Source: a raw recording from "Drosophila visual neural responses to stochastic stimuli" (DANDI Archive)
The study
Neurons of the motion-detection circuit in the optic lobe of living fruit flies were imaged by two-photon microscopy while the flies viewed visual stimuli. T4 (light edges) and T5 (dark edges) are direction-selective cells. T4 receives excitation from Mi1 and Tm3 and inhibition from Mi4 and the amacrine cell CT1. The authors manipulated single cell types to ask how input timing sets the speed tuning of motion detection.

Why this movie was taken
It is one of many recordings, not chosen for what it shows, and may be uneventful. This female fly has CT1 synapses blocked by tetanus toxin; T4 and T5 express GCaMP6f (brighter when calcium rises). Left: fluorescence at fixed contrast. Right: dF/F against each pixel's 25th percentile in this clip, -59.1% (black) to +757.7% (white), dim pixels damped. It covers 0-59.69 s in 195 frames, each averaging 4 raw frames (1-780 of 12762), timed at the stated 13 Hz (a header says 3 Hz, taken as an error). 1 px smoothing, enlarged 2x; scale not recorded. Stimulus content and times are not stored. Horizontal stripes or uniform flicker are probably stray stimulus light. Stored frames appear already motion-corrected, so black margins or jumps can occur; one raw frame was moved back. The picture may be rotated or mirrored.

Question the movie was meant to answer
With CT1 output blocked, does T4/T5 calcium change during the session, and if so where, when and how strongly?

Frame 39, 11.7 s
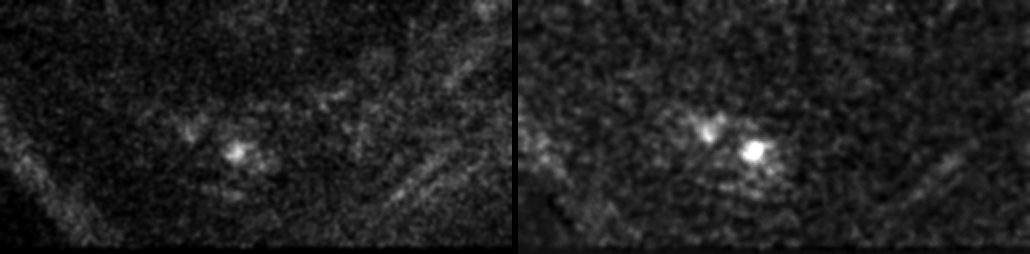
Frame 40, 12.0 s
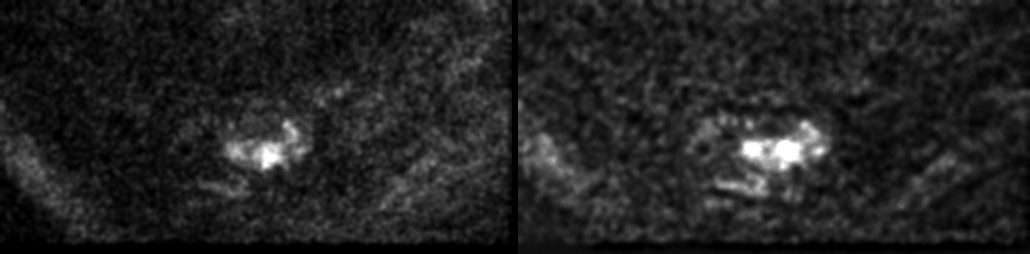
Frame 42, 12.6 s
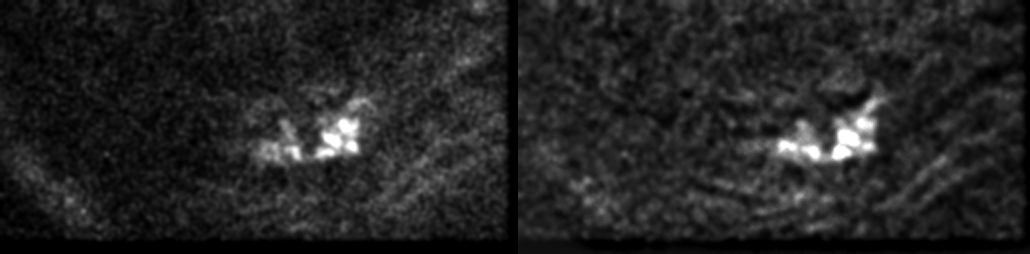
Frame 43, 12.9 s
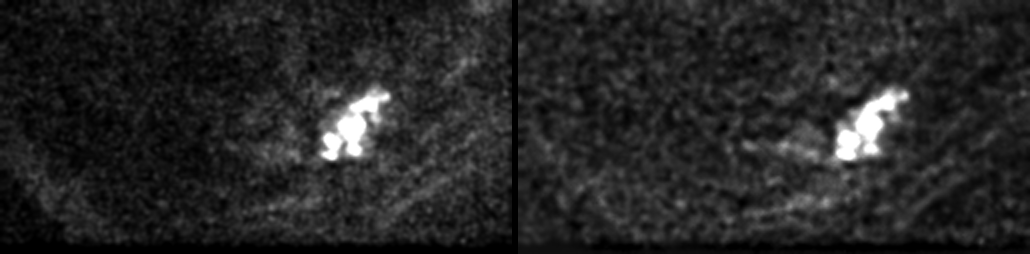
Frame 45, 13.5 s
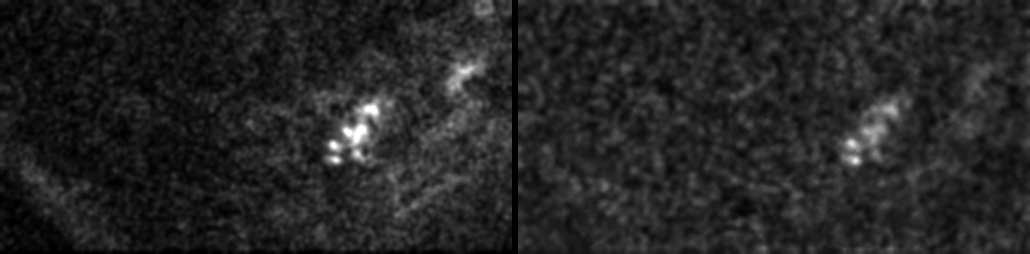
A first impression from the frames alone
Opposite sweeps appear to use two parallel lanes, each serving both light and dark ramps. Frames: the first light sweep (11.7-12.9 s) and the weak inner patch plus cluster of the first dark ramp (23.4-24.6 s) lie below the resting strand. The second light sweep (34.2-35.7 s) and second dark sweep (46.2-48.0 s) run away from the band, mostly along that strand and above the first path. At the same distance from the band the arbors differ in depth, with only partial overlap. Known from other work: T4 and T5 subtypes with the same preferred direction share a lobula plate layer, and neighbouring layers can prefer opposite directions. Inference: the lanes may be two such layers, with T4 answering light and T5 answering dark edges in each. That would explain why the arbor site changes when the sweep reverses, and would mean that much direction selectivity survives without CT1 output. The notes report the reversal and the different site, but not a lane-by-direction rule holding for both polarities.

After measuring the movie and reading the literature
Opposite motion lights two separate arbor bands
In one fly whose CT1 cell is genetically blocked, activity waves running in opposite directions light two neighbouring depth bands of motion-detector arbors; one band clearly does so for both brightening and darkening edges, the other only weakly for darkening, as the known layer map predicts and a control fly shows more clearly.

T4 and T5 send their terminals into four lobula plate layers, one per cardinal direction. T4 and T5 of the same preference share a layer, and neighbouring layers can hold opposite directions (established; PMC7069908). The first reader suggested that this movie, from a fly with CT1 output blocked, shows two such lanes, each serving both polarities. What could not be tested comes first: there is no layer marker, no stimulus record and only one cycle.

Stray background light rises and falls on a roughly 12 s clock, so the waves can be tagged as light or dark. The first light and dark waves run towards the oblique band; the second pair runs away from it. At the same distance from the band, the first pair peaks at depth y = 80 and the second at 55-56. Displacement of at most 5 px, of the wrong sign, cannot create this gap, nor can averaging four raw frames.

The two lanes are clear for light in 2 of 2. For dark, 1 of 2 is clear. The upper lane gives 138 to the wave running away and 21 to the other. The lower lane gives 36 and 28, so its dark response is above every quiet window (maximum 14.6) but hardly directional. The strong dark response in that direction sits in the varicosity cluster (335 against 26). Light and dark preferences agree across the field (rho 0.63-0.75), also without the cluster (0.72), but the agreement comes mainly from the second dark wave.

A control fly carrying the toxin gene without a target shows the same clock, the same reversal and two continuous bands of opposite preference for both polarities (rho 0.68-0.73). A second control agrees moderately and a third is inconsistent. Neither of the other two CT1-block flies shows the agreement, but one registers poorly and the other barely responds.

The best explanation is the textbook direction map in a sparse optical slice. That the lanes are lobula plate layers is inferred. The source paper could not be opened; its abstract describes CT1 as tuning directional signals and does not mention layers.

Beyond the textbook there is only survival of the map with CT1 blocked, in 1 of 3 such flies, with lanes chosen by their preference and the block unverified. Blocking the inhibitory cells C2 and C3 reduces T4/T5 selectivity (PMC13211874). A lower-lane patch at 32 s and cluster firing at about 20, 40.5 and 43.3 s follow no identified sweep. The lanes are real, the both-lane dark rule is half shown, and novelty is low.

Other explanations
1. Frame displacement moves one set of arbors vertically. For: up to 5 px in L1. Against: the offset is 24 px and the shift has the wrong sign to create it. Under 3%.
2. Different cells or retinal positions sampled in each sweep, with no direction preference. For: single cycle, sparse arbors, off-sweep firing of the cluster and patch. Against: lanes overlap in x (100-145), each is nearly silent in the opposite light sweep, and control 15982667 shows continuous bands. About 5%.
3. Adaptation or order effects. For: one cycle, fixed order. Against: the upper lane is silent in L1, the first sweep, and active in L2 and D2. About 3%.
4. The lower lane is a T4-dominated or dendritic site rather than a layer shared by T4 and T5. For: weak, nearly unselective dark response, no marker. Against: the cluster continuing that path responds strongly to D1, and the control has shared bands. About 12%.
5. Processing (projection, averaging, baseline). Each frame averages 4 raw frames (0.31 s), which blurs sweep timing but cannot create a 24 px depth offset. No depth projection is described. The 25th-percentile baseline affects gain, not position, and the measurements use the fluorescence panel. The 60 s excerpt limits the data to one cycle, so chance in the weak lower-lane dark response cannot be excluded. Under 2% for the lanes themselves.

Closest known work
Nearest: PMC7069908 (opened at passages), a review of Maisak et al. 2013. T4/T5 calcium imaging shows a different cardinal direction in each of four lobula plate layers, identical for T4-only and T5-only lines, with T4 answering ON edges and T5 OFF edges; neighbouring layers represent opposite directions. Same: the lane-by-direction rule. Left as new: only that it is seen in one fly of a CT1-block genotype.
PMC5047565 (opened at passages): maps of T4/T5 terminals in lobula plate sublayers during grating motion. Same map; no CT1 block in the passages read.
PMC13211874 (opened at passages): blocking inhibitory cells C2/C3 reduces T4/T5 direction selectivity, similarly in every layer. Related manipulation; CT1 only discussed in the passages read.
PMC5582866 (abstract only): four T4 and four T5 subtypes tuned to cardinal directions.
PMC8371135 (opened at passages): CT1 as input to T5; the passages read give no T4/T5 imaging under CT1 block.
PMC10522332 (opened): no CT1 passage found.

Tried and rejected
- Frame displacement as the source: masked registration and the unregistered comparison both keep the offset.
- Lane-threshold dependence: the same pattern for 12 settings.
- The cluster as sole driver of the light/dark agreement: rho 0.72 without it, but the agreement then comes from D2 (0.56), not D1 (0.09).
- Wrong-window correlations: -0.20 to 0.21 against 0.75; 0.30, 0.03 and -0.25 against 0.71.
- Circular-shift null: 95th percentile 0.35 against 0.63.
- A first registration script failed on a library option and was replaced by a bounded correlation search with a self-test.
- Reading the weaker dark agreement in the other two CT1-block flies as an effect of the block: untestable. Registration is poor in 15982280 (minimum correlation 0.36, shifts at the search limit) and 15982713 hardly responds (15 bins).

